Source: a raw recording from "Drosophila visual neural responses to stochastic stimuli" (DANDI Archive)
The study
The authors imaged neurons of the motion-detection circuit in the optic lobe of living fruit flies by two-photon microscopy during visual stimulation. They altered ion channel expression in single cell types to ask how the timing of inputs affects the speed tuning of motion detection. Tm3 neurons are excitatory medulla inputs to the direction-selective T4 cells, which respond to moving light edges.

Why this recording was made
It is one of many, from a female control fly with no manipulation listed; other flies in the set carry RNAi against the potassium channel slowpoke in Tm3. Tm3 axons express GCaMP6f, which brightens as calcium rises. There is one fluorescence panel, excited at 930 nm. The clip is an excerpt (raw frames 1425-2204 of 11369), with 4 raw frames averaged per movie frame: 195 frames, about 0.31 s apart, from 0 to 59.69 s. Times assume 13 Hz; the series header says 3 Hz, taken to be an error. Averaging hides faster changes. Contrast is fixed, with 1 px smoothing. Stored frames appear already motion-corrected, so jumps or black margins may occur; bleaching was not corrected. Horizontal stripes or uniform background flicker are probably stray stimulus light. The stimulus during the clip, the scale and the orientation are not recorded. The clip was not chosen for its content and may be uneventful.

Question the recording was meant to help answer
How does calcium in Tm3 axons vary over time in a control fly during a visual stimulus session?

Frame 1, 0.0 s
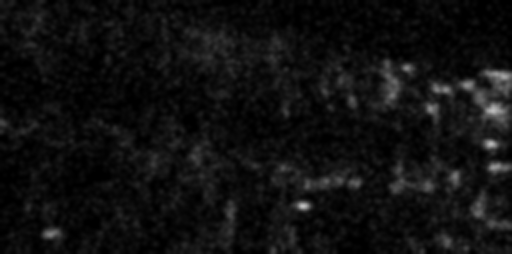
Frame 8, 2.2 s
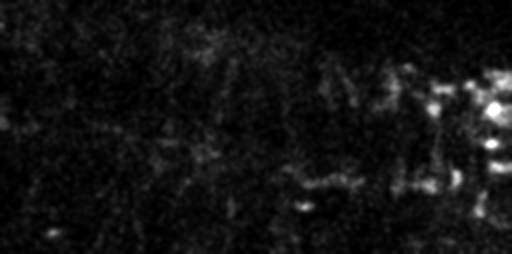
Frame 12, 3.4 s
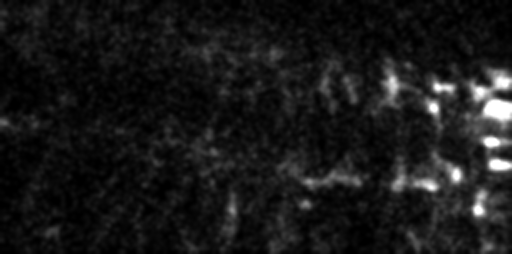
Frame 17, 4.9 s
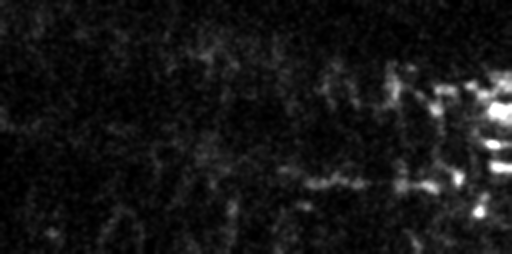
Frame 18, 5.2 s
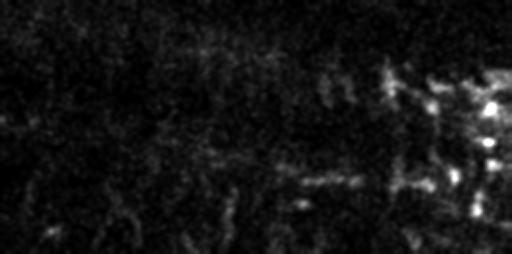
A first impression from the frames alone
Tm3 axonal calcium rises recur about every 10 s. Seen: rises start near 2, 12.5, 22, 32.5, 42 and 52 s in the same boutons, with troughs near 10-12, 18-21, 31-32, 40-41 and 51 s. My earlier notes found that a 10 s cycle captures about two thirds of the edge bouton's variation and that three other control flies show a similar period, weaker in two of them. The background lists no stimulus timing. Inference: an imposed stimulus cycle is most likely. A slow internal state, rhythmic gain change or periodic tissue movement would be more novel.

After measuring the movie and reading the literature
Tm3 axons follow a ten-second visual stimulus cycle
In the fly imaged here, calcium in bright visual axons rises about every ten seconds, in step with a switch between about five seconds of steady and five seconds of changing screen pattern that can be read from faint stray light in the same frames.

Tm3 neurons report brightness changes to the motion circuit, so the first question about a regular calcium rise is whether the screen made it. Here it very probably did. No stimulus log, dark recording or calcium-insensitive marker was available, so the cause is established from stray light, not from a log.

The observation holds. Edge boutons rise in 6 of 6 cycles to 1.6-2.2 times baseline; a 10 s sinusoid explains 63% of the variance against at most 34% in a matched null. In-plane shifts carry no such cycle, and the corner changes by under one grey level while the edge changes by thirty. Frame averaging, contrast and smoothing would not create it; excerpting leaves only six cycles.

The stimulus itself leaves a trace. Fine row stripes common to far-left and far-right dark pixels, which independent noise cannot produce, wax and wane with a 130-frame (10 s) cycle in 6 of 6 movies, this one included (p 0.001 each), and survive brightness regression in 6 of 6, although R2 here falls from 0.18 to 0.08. Static-epoch onsets agree across 4 of 4 control sessions on raw-frame number (p 0.0095), as a shared script would give. Edge boutons are 97 in the dynamic and 67 in the static epoch. In control 2619 the switch is visible by eye, and kymographs show it there and in both slowpoke flies.

Several measurements went the other way. My first flicker index was partly tissue brightness: corrected, it held in 2 of 6 movies and not in this one, so it is withdrawn. Broad stripes were significant in 1 of 6, and field-average calcium phase did not agree across the controls (p 0.43). Calcium is higher in the dynamic epoch in 5 of 6 movies; 2632 is reversed because its bright edge region opposes the left field. A corner spectrum failed in this movie and 2632.

Three selected spots here and one region in 2632 fall in the dynamic epoch. A stochastic surround is known to reduce Tm3 step responses, which makes surround suppression one candidate; screen coverage, other cells and z-motion remain open.

What the screen showed is inferred from the dandiset title. The source paper could not be opened. The nearest paper opened already shows stimulus-evoked calcium rises in Tm3 terminals; stimulus bleed-through at a similar imaging set-up is also known. The finding is ordinary.

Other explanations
1. Internal rhythm: about 1%. Against: screen stripes cycle in the same frames, and 4 of 4 control sessions share the stripe phase. For it: calcium phase alone does not agree across the 4 controls (p 0.43).
2. Tissue movement or focus change: about 1%. Against: shifts carry no 10 s cycle in the main movie; antiphase spots do not move in plane. Z-motion was not testable in one plane and one channel, and could contribute to the antiphase spots.
3. Stray light adding to boutons: under 1%. Against: 0.9 grey level in the corner versus 30 in the edge; on-off map follows axon shape.
4. Stripe measure driven by brightness rather than light: low. Against: covariance is unbiased by independent shot noise and survives regression in 6 of 6. For: regression more than halves R2 in the main movie, from 0.18 to 0.08.
5. Rhythmic gain change on top of the stimulus: not excluded for cycle-to-cycle height, not needed for the period.

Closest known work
Nearest: PMC10256145 (opened): stimulus-evoked GCaMP6f rises in Tm3 axon terminals, 48% of peak under a stochastic surround. Same: cell type, compartment, indicator, stimulus-driven rise. Differs: luminance steps, layer M10 only, no 10 s cycle in the passages read.
PMC6823504 (opened): two-photon imaging of Drosophila Mi1 at about 13 Hz during full-field stochastic stimuli, and mild stimulus bleed-through subtracted from line scans. Same: imaging rate, stimulus class, bleed-through. Differs: Mi1, voltage and glutamate indicators, no 10 s cycle in the passages read.
PMC7069908 (opened): Tm3 as band-pass T4 input.
PMC8371135 (opened): some Tm9 cells show decreases, likely viewing outside the screen; different cell type.
PMC13211874 (opened): Mi1, T4 and T5; no such cycle in the passages read.
PMC4243710: not available.
One search for slow optic-lobe rhythms gave no matching fly paper.
Left as new: nothing about the 10 s rise; only the unexplained antiphase structures, in 2 of 6 movies.

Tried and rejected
Motion offsets as cause. Corner mean as stimulus readout: mixed with tissue light. Row-flicker index: withdrawn as brightness-contaminated. Corner stripe spectrum: works in 3 of 5 movies tested, not in the main movie or 2632. Broad-band left-right correlation: 1 of 6. Calcium phase agreement across controls: not significant. Kept: fine-stripe left-right covariance, 6 of 6, which is strongest in 2619, where the stripes are visible by eye.
Processing: averaging 4 raw frames, fixed contrast and 1 px smoothing do not make a 10 s cycle; averaging may alias screen refresh into stripes but cannot by itself switch them on and off. Excerpting limits each movie to six cycles.

